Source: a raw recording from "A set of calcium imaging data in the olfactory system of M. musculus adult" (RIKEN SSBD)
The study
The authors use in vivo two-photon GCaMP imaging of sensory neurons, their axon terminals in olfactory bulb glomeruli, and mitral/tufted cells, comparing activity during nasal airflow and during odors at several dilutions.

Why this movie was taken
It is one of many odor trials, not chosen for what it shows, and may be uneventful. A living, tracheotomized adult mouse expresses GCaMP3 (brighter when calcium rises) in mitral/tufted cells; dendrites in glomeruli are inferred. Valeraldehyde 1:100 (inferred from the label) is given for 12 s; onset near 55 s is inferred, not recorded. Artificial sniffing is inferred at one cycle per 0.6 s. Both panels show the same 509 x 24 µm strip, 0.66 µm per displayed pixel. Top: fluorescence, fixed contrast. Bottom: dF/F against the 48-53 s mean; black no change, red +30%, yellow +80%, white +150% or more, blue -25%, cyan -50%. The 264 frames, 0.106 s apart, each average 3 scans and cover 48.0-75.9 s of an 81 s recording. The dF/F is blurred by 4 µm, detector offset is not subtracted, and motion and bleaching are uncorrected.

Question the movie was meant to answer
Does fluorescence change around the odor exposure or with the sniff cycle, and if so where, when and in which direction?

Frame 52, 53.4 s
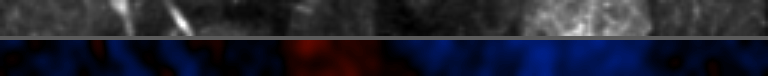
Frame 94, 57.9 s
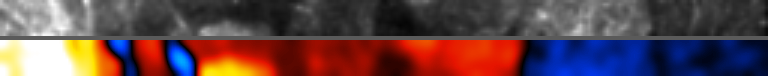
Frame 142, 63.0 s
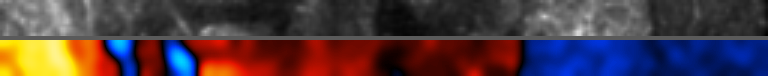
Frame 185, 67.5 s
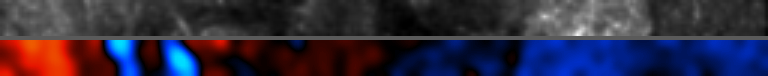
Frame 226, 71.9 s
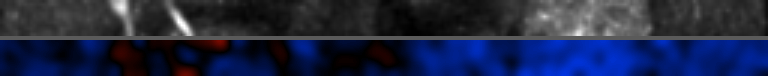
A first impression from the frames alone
Two neighbouring processes are suppressed on different schedules while the neuropil around them stays excited. Seen: at 56.0 s the process nearer the end territory is still above baseline, while the one beside the dome is already near zero within raised neuropil. The dome-side process is negative by 56.7 s and the other by 57.5 s. Both stay strongly negative to 67.8 s, with the neuropil strip between them still positive for most of that time. By 68.7 s the dome-side process has largely recovered; the other is still clearly low at 69.4 s. Earlier notes put the falls at 56.1 and 56.8 s and full recovery near 70 and 71 s, in sniff-spaced steps, so the cell suppressed first also recovers first. Established: odor can inhibit mitral/tufted cells through periglomerular and granule circuits. Inference: two cells are silenced individually, with latencies of about 1-1.5 s, much slower than the 0.2 s excitation. That suggests recruited or accumulating inhibition, or withdrawal of tonic drive. The stepped recovery suggests that each sniff tests whether the cell can fire.

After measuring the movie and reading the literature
Two neighbouring nerve-cell branches silenced by odor in turn
In one mouse smelling valeraldehyde, two bright, sniff-following nerve-cell branches about 40 µm apart went dim while the tissue between them brightened, the right one leading in three of four trials; in the fourth trial the right one was already stuck in a steady bright state and dimmed only briefly.

Missing first: no z-stack, blank, other odor, spike or glutamate data exist here, so mechanism is untested. Everything rests on one pair of processes in four trials.

Two bright processes lie between an odor-excited end territory and a dome. Before odor both follow the sniff, about 110 ms behind the right-hand territory. Under valeraldehyde they lose about 60% of their fluorescence and most of that rhythm while the strip between them brightens. This happens in A in four of four trials and in B in three of four. Stopped firing is the natural inference.

B falls before A in three of four trials and recovers first in all three where recovery can be scored. In those three files the lead stayed positive over 16 analysis settings and 23 mask choices, but with lower-row masks in file 21 it shrank to 0.11-0.21 s, one to two frames. In file 22 A fell first.

Two inferences need trimming. Raw half-falls come 1.0-1.4 s (B) and about 2.1 s (A) after excitation starts, yet part of this is indicator decay; with 0.5 s decay assumed, drive halves at about 0.6-1.0 s and 1.4-1.5 s. A falls more slowly than the end territory decays, so gradual inhibition of A is not excluded. The stepped recovery looks like the ordinary rhythm regrowing, faster in B. Both rise together in two of three trials; in file 25 A starts 0.43 s later. It does not show that sniffs test the cell.

Could processing have made this? Frames average three scans, limiting timing to about 0.1 s. The strip hides cell bodies and parent glomeruli, and motion is uncorrected. Measured drift would change these signals by about 7%, not 60%. The gray panel, not only the dF/F normalisation, shows the dimming.

File 22 shows independence: A is silenced while B, already brightening before odor, dips to a minimum near 58.9 s and climbs back during the exposure. Its lost rhythm persists in never-clipped pixels. It happened once, and saturation or ill health could explain it.

The nearest opened paper, PMC3578271, already describes continuously active juxtaglomerular neurons inhibited by odor, with spike recordings. PMC8059884 favours withdrawn drive, so inhibition and lost drive both stay open. The likely source paper could not be read. What is left as new is a mostly repeatable order in one pair and one single-trial escape.

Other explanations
1. Focus or lateral motion, under 5-7%. For: thin processes, no z data, slow drift, and texture correlation falls slightly. Against: simulated shifts of the measured size change F by about 7% at most, against a drop of over 50%; other structures keep their texture; file 22 separates the two processes.
2. Neuropil contamination makes the order, about 20% for the fall. For: raw A peaks at 0.65 at 55.7 s beside excited tissue; subtraction shortens the lag, and with lower-row masks the fall lead shrinks to 0.11-0.21 s in file 21. Against: the lead stays positive in every setting and appears again in recovery, when the neuropil is near baseline. About 5% for the recovery order.
3. Indicator kinetics or saturation. For: falls resemble GCaMP decay. Against: the brighter process falls first, and the order survives deconvolution. It explains part of the latency, not the order.
4. Withdrawn drive (sensory-neuron inhibition or reduced external tufted drive in unseen parent glomeruli), about 40%. For: PMC8059884 links most suppressive responses to reduced glutamate; the right territory also dims by about 20%. Against: the visible surrounding neuropil brightens, but it may not be theirs.
5. Depolarization block, about 5%. For: a brief net rise of A at 55.7 s, dependent on neuropil weight. Against: calcium then falls far below baseline.

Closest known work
Nearest, PMC3578271 (passages read): same - 'INHIBITED' juxtaglomerular neurons, continuously active, slow-onset calcium falls with odor, quick resumption, median 88% fall in spike rate recorded directly. Differs - synthetic dyes, no repeated order between two neighbours under controlled sniffing, and no single-trial escape in the passages I read. That is all that is left as new.
PMC8059884 (passages read): same - suppressive mitral/tufted calcium responses. Differs - glomerular, with glutamate; suppression rarely found where glutamate rises.
PMC6597857 (passages read): same - artificial inhalation, suppression detectable only with enough baseline activity, which fluctuates. Differs - 0.25 Hz, no paired order.
PMC4219419 (passages read): no paired suppression in those passages.
PMC6367436 (abstract opening only): lateral inhibition scarce and cell-type dependent.
PMC4684409 (abstract opening only): persistent firing in accessory-bulb mitral cells, a distant lead.

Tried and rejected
Display clipping as the cause of B's flat state in file 22: rejected with never-clipped pixels; within that file clipping did rise, from 0.4 to 12 pixels of about 270. Shift estimates from the process region are biased by its own dimming and are reported but not relied on. My first statement that recovery begins in the same sniff cycle in both was too broad: it holds in 2 of 3 trials by a floor + 4 SD rule. My first statement that the raw half-falls of both exceed 1-1.5 s was wrong for B. One check script stopped on an error in file 22 and was rerun. Some masks had too few pixels and gave no value: 4 of 27 choices.

